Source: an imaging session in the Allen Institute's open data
# Seven familiar pictures hold VIP cells down, and one lets them go

In this patch of mouse visual cortex, nearly every recorded VIP interneuron had the same favourite picture. Of eight photographs that the mouse knew well, seven kept the cells nearly quiet. Under the eighth they became active together and stayed active for as long as it kept flashing. Yet that picture raised them only to about the level they reached when the mouse faced a blank grey screen.

The simplest reading is that these cells are active by default in a running mouse, and that most familiar pictures suppress them. Much of the session fits this idea. The cells are quietest just after a rewarded change of picture, creep back over the following minute, and surge when a flash is left out. Their apparent preference may be for the picture that inhibits them least.

## The circuit and the experiment

VIP cells are inhibitory neurons named after the vasoactive intestinal peptide they make. Other work shows that they inhibit somatostatin (SST) interneurons, which in turn inhibit both pyramidal cells and the VIP cells themselves. Active VIP cells can therefore free pyramidal cells from inhibition. Running recruits VIP cells (Neuron 2018, PMC5946730). Weak, low-contrast patterns favour them, whereas strong patterns favour their SST rivals (eLife 2020, PMC7591255).

The cells described here lay 175 micrometres deep, in layer 2/3 of the primary visual cortex of a five-month-old female mouse. They carried the calcium indicator GCaMP6f. For an hour the mouse watched a photograph flash for a quarter of a second every three quarters of a second, and earned water by licking when the photograph changed. She had seen these eight images in 21 earlier sessions. On 121 occasions a flash was omitted. Five minutes of grey screen came before and after the task, and ten showings of a 30-second film ended the session.

This mouse was restless. She ran during 94% of the task, at a median 32 cm/s, and braked for a speculative lick about every three seconds. Premature licks postpone the change, and they cut short 939 of her 1,051 trials. She thus saw only 100 changes, and a series of repeats of one image could last almost five minutes (median 23 seconds). Her impatience exposed how the circuit behaves under long repetition. She did attend to the pictures: she licked in time after 71% of changes, against 29% of comparable unchanged flashes.

Of 45 recorded regions, 16 were clear cell bodies. The other 29 were faint, and some are probably dendrites or axons. Unless stated otherwise, "activity" is the mean fluorescence of the 16 cell bodies, as a percentage above their quiet level in the task. Differences are in percentage points, and ± gives a standard error.

## One image leaves the whole population on

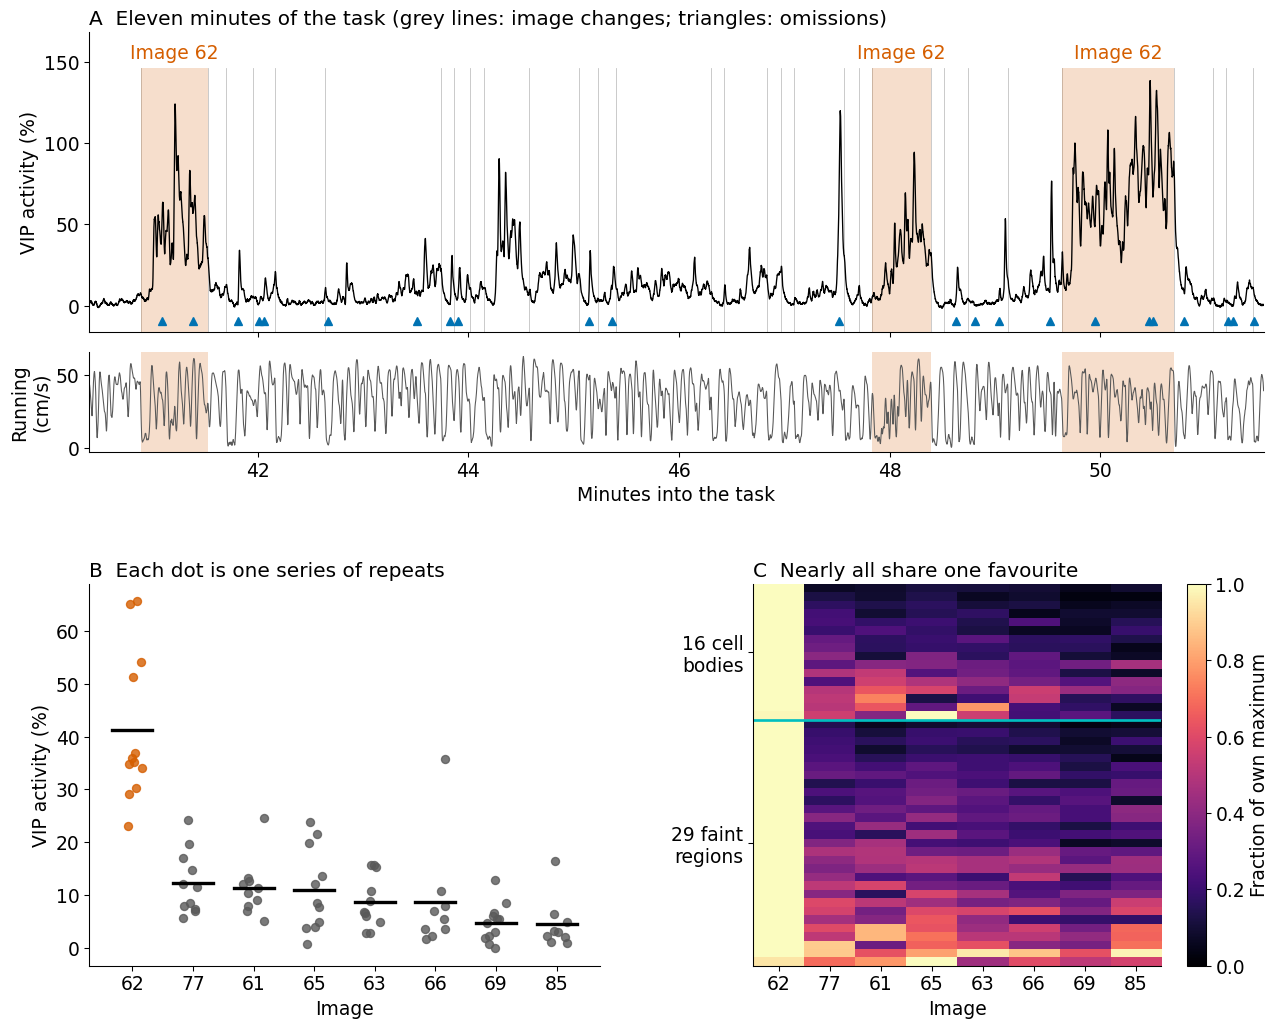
Between 6 and 30 seconds into a series, leaving aside the moments after omitted flashes, activity averaged 41% under the picture catalogued as image 62. Under the other seven it averaged 9%, ranging from 4% to 12%. Only 4 of their 73 series exceeded the weakest of the 12 series of image 62. No shuffle of the image labels, out of 5,000, produced so strong a favourite.

Image 62 was the favourite of 15 of the 16 cell bodies and 28 of the 29 faint regions. At least 14 cell bodies preferred it in each half of the session taken separately, and 15 did after full subtraction of the surrounding tissue's glow. Behaviour does not explain the preference. The mouse ran at 36 cm/s under image 62 and at 35 cm/s under the rest, with nearly identical pupils. The difference remained 32 ± 4 points after allowing for running, pupil, licking, gaze, brain movement and time in the session.

The activity had little of the rhythm of the stimulus. It stood at 40% both around the flashes and late in the gaps between them. It also took time to appear, perhaps because the mouse first stopped to drink. After a rewarded change to image 62, the cells sat at 8% during seconds two to five and reached 28% only in seconds six to eight.

The cells were not identical. Their joint pattern identified which of the other seven images was showing in 53% of held-out series, where guessing gives about one in seven. Up to three cell bodies had another favourite, depending on which stretches of the task are counted. A shared signal dominates, with smaller individual differences on top.

Neighbouring cells view roughly the same part of the screen. A plausible guess is that image 62 has little contrast there and so recruits little SST inhibition. The pictures were not available to check this. If the guess is right, VIP cells in another part of the visual map should favour another image.

## A blank screen does as well as the best picture

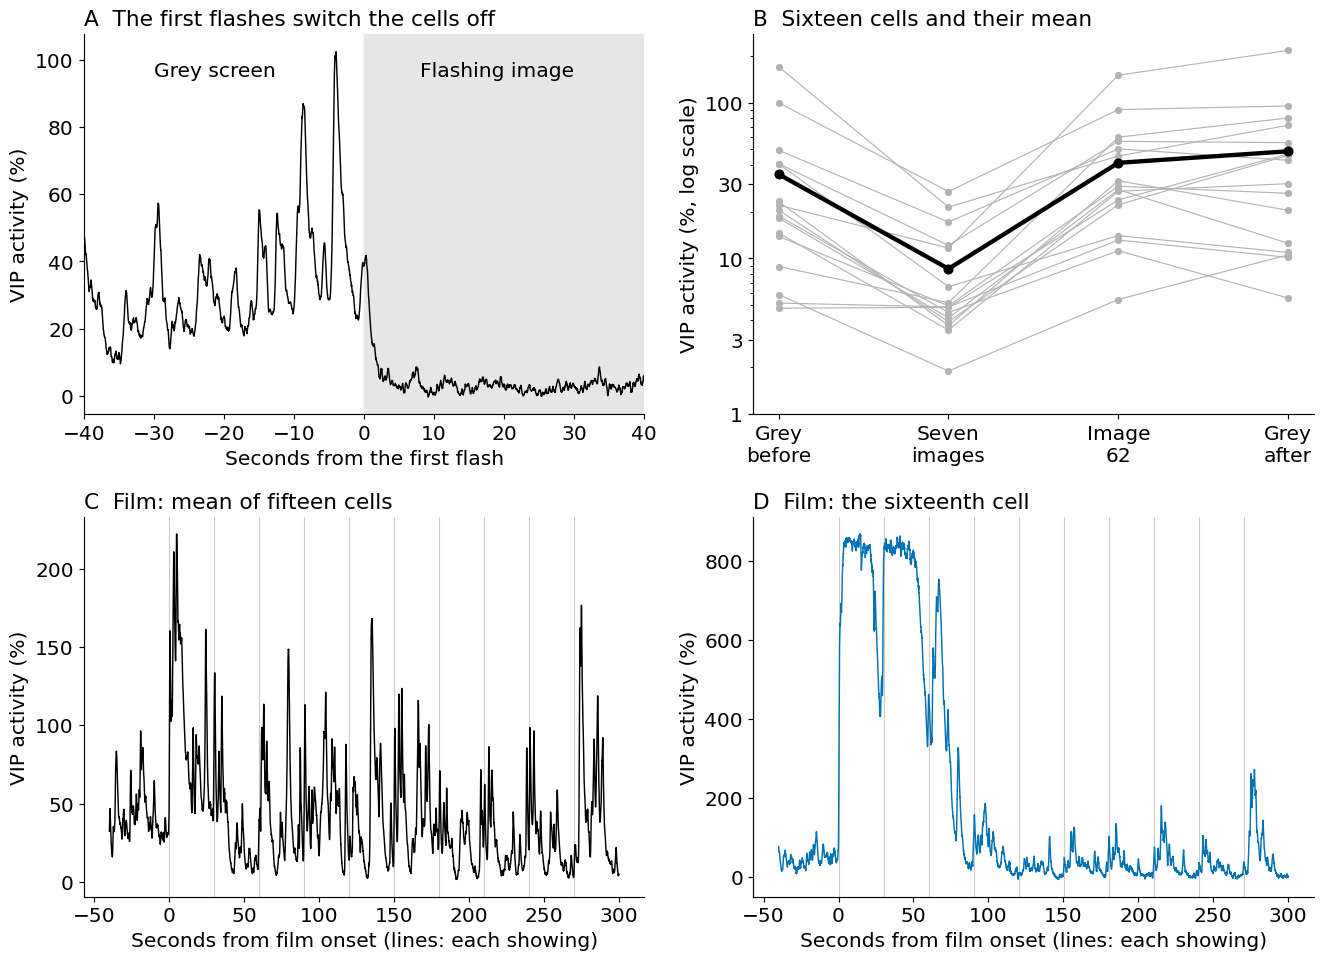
Activity averaged 35% on the grey screen before the task and 49% on the grey screen after it, bracketing the 41% under image 62. The first value omits the opening minute of the recording, which began with an unexplained surge to about 210%. When the flashes first began, the population fell from 36% to 6% within three seconds and then settled near 3% (panel A). The mouse kept running, and had not yet received any water. Fifteen of the 16 cells were more active on the first grey screen than under the seven suppressive images, and all 16 were on the second. At matched running speeds, the two grey periods gave 36% and 51%, against 15% for the task as a whole.

The cells most active under image 62 were also those most active on the later grey screen. Their rank correlation was 0.85, or 0.83 after allowing for each cell's brightness. The match to the earlier grey screen was weaker, at 0.51, so the resting pattern itself shifted over the hour. The other seven images together matched both grey periods at about 0.6, so image 62 had a special resemblance only to the later one.

The later grey screen also brought spontaneous population bursts, about five a minute. These recruited the cells in similar proportions to omitted flashes (rank correlation 0.74, or 0.4–0.7 after allowing for some cells always giving larger signals). An omission may therefore call up a pattern that the circuit also produces unprompted.

Suppression of VIP cells by familiar images is known from this task (eLife 2020, PMC7043888). This session shows how unequal the images can be. The resemblance between image 62 and grey favours weak suppression as the mechanism, although calcium signals cannot exclude a balance of added excitation and inhibition.

## A rewarded change silences the cells

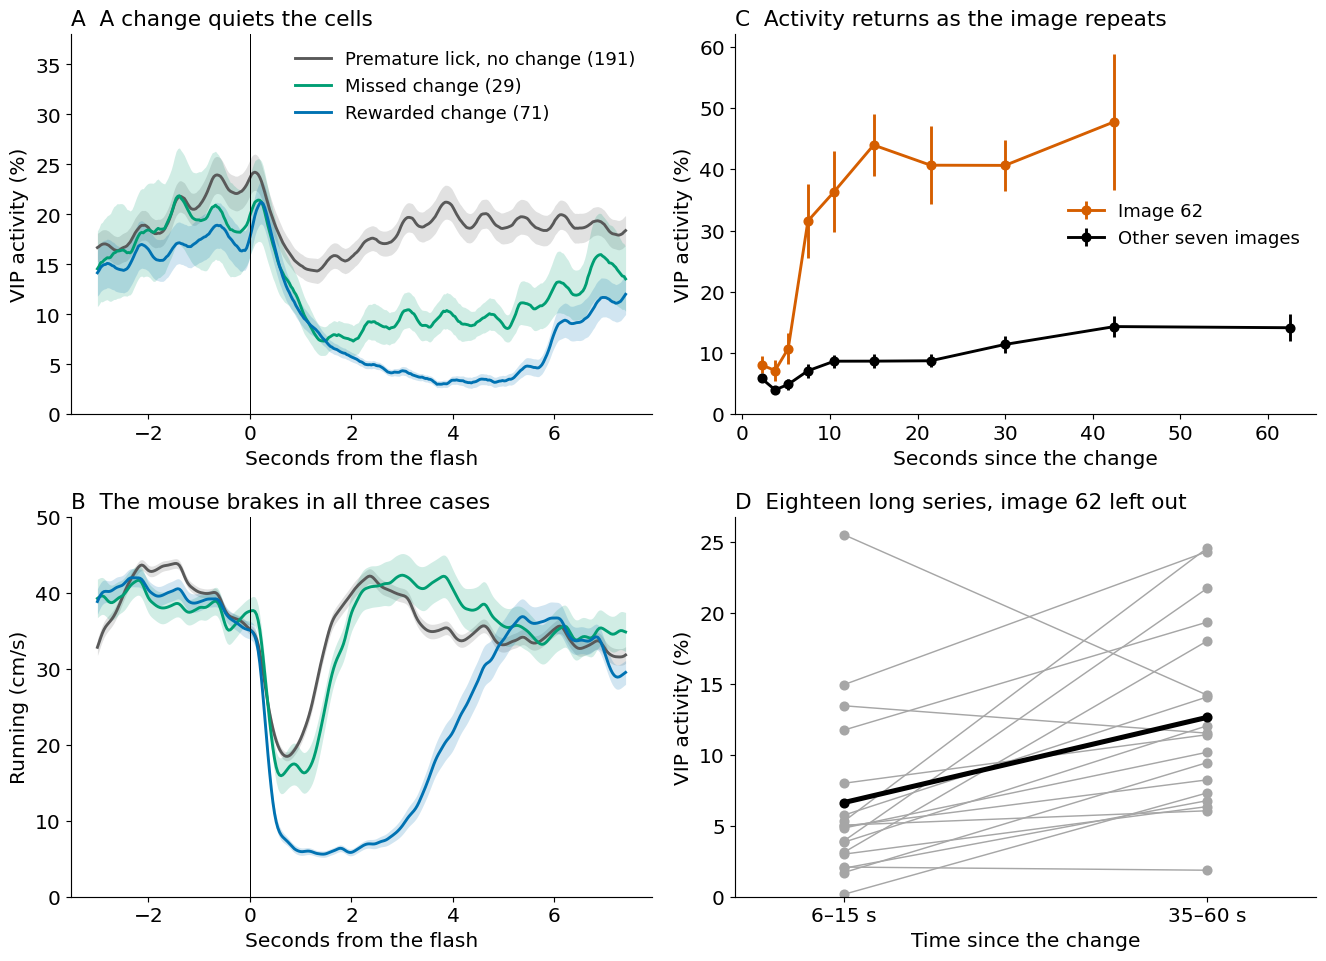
A new image first gave the cells a small push, 3.8 ± 0.9 points more than the preceding repeat had. What followed was larger and opposite in sign. After the 71 rewarded changes, activity fell from 16% beforehand to 4% two to five seconds later. Firing, as inferred from sharp rises in calcium, dropped by 97%. All 45 regions declined on average, and none showed a burst when the water arrived.

This differs from an auditory task in which reward excited most VIP cells across the cortex, including visual cortex (eLife 2022, PMC9683790). That result concerned initial learning. This mouse was well practised, and she nearly stopped running to drink, which probably removed some of the cells' drive. Stopping alone may not silence them, since three pauses on the later grey screen lowered activity only from 49% to 32%.

Missed changes help to separate the picture from the water. On 18 of the 29 misses the mouse licked just too late, so an average miss involved much the same braking as a premature lick (panel B). After premature licks with no change, activity dipped and recovered, going from 20% beforehand to 19% at two to five seconds. After misses it went from 19% to 9%, although the mouse was back at full speed.

The evidence from misses is modest. Leaving out changes to or from image 62, the fall was from 13% to 8% and was not significant by itself, though activity still ended 6 ± 2 points lower than after comparable premature licks. The fall after rewards survived that exclusion intact. Two influences may add together: a fresh image recruits fresh inhibition, and stopping to drink withdraws excitation.

## Activity creeps back over tens of seconds

Under the seven suppressive images, recovery continued long after the mouse had finished drinking (panels C and D). Eighteen series of these images lasted at least 45 seconds. Within them, activity rose from 6.6% at 6–15 seconds to 12.6% at 35–60 seconds. It rose in 15 of the 18 (p = 0.002). The average levelled off near 14%, still far below the grey-screen level, and individual series climbed in irregular bursts.

Running also increased a little over these series, from 31 to 34 cm/s. With running, pupil, licking and brain movement accounted for, each doubling of the time since the change still added 3.2 ± 0.6 points. The indicator is too quick to produce such a build-up, since brief responses decayed by half in about 0.4 seconds.

Either the picture or the water could set this clock, since all but three of the long series began with a reward. Within series that followed a reward, activity climbed by 3.7 ± 0.6 points per doubling. After a miss it already stood at 13% by 6–15 seconds and climbed little further (0.5 ± 1.2). That hints at a slow recovery from the reward, but series after misses were mostly short and late in the session. Little carried across a change: series that followed image 62 were no more active than others.

During a sustained high-contrast stimulus, VIP cells are known to grow more responsive while most SST cells weaken, with time constants of about three to eight seconds (Nature Communications 2022, PMC8873261). The rise here takes tens of seconds and persists across grey gaps. Slow adaptation of the image-specific pathway that inhibits VIP cells could explain the climb, and so could a slow return of drive after drinking. Both remain hypotheses.

## The omission response vanishes just after a reward

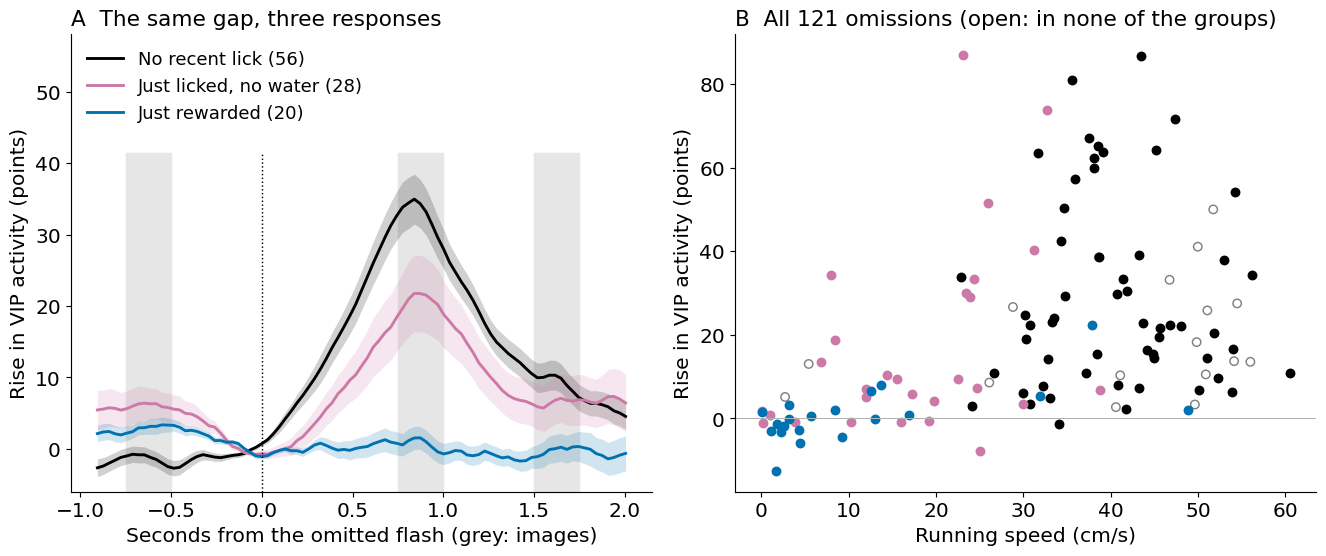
VIP cells are known to ramp up when a familiar image fails to appear (eLife 2020, PMC7043888), and these did. Fifteen of 16 cell bodies, and 43 of all 45 regions, responded more than at randomly chosen flashes. The mean rise was 20 ± 2 points, and fluorescence peaked at 39%. Inferred firing grew ninefold through the gap and collapsed about a tenth of a second after the next image arrived. Running and brain position barely changed during the ramp.

The same gap had very different effects at different moments. Away from changes and rewards, and with no recent lick, the rise was 29 ± 3 points. Just after an unrewarded lick it was 17 ± 4. Within five seconds of a rewarded change it was 1 ± 2, indistinguishable from nothing across 20 omissions.

Locomotion accounts for part of this. The response grew with running speed (rank correlation 0.52), though not beyond about 25 cm/s, and slow running without any reward already reduced it to 7 ± 2 points. A recent rewarded change still removed 11 ± 3 points after allowing for speed. A change alone was not enough to abolish the response, since six omissions soon after missed changes, with the mouse running fast, gave 14 ± 3 points.

These cells thus make an unreliable alarm for a missing stimulus. They behave as if the gap lifts inhibition and uncovers whatever drive the animal's state supplies. Electrical recordings in this task likewise found that visual cortical neurons ramp through an omission without marking the moment the image was due (Science Advances 2025, PMC12094227).

Two details resist the simplest version of this account. First, the ramp here steepened after that moment. A firing threshold could produce the bend, but so could an expectation signal, and a task with one fixed rhythm cannot tell them apart. Second, 11 omissions under image 62 still added 22 ± 6 points and carried the cells to 68%, above the grey-screen average. Either that picture also inhibits them somewhat, or the gap brings excitation of its own.

## A film drives the cells hardest on its first showing

Visual input could also push these cells far above their grey-screen level (second figure, panels C and D). When the film began, the mean of fifteen of the cells rose from 45% to 97% over the first showing. It fell to 32% on the second and averaged 37% over all nine repeats. Running was similar on the first two showings, at 46 and 49 cm/s, and so was pupil size. Even from the third showing on, 14 of the 16 cells followed the film's time course more consistently than chance.

The sixteenth cell was extraordinary. It was the only cell body with no omission ramp, responding instead when the image returned. At film onset it leapt to about 830%, with a flat top that suggests a saturated indicator. It stayed above 600% for 55 of the first 69 seconds. From the fourth showing onward it averaged only 21–65%. It had also briefly passed 700% in the surge that opened the recording. It may belong to a different VIP subtype, but one cell cannot establish that.

Activity therefore moved in opposite directions over repeats, rising under a familiar still image and falling under the film. Novel images are known to excite VIP cells (eLife 2020, PMC7043888), and a film after an hour of stills may engage the same input. The film began only once, and the mouse may have seen it on earlier days, so novelty is a guess.

## The cells say little about the mouse's next move

The population moved together during the task. Pairs of cell bodies had a mean second-by-second correlation of 0.45, compared with 0.22 and 0.30 on the two grey screens. Arousal explained little of this shared signal. It correlated at only 0.19 with pupil size and 0.14 with running speed, perhaps because this mouse so rarely rested. Her 242 rapid eye movements were followed by no net change in activity (−0.2 ± 0.5 points).

Nor did high VIP activity go with better performance. Activity just before caught and missed changes was alike, at 18% and 19%, though most misses were only late licks. She caught 7 of 11 changes away from image 62, which had kept the cells active, and 64 of the other 89. Such small counts could hide a moderate effect.

Activity did tend to rise before premature licks, but it predicted them weakly in held-out data, scoring 0.57 on a scale where 0.5 is chance and 1 is perfect. Her running, recent licking and the task context scored 0.81, and adding the VIP cells left that at 0.81. The likely explanation is that the cells follow her cycle of running and braking.

## What this circuit appears to do

In this one field of one mouse, VIP activity depended on which picture was present, how long ago the last change or reward had come, and whether the animal was running or drinking. A single arrangement could account for most of it: a shared drive linked to the animal's state, opposed by visual inhibition that differs between images. The slow recovery could arise on either side of that balance. The film suggests a separate, quickly fading excitation as well.

No SST or pyramidal cells were recorded, so the inhibition is inferred. If the known wiring applies, this patch of cortex frees its pyramidal cells more when its input is blank, or perhaps merely weak, than under most familiar pictures. That would raise sensitivity when there is little to see, although no benefit to this mouse's performance could be detected.

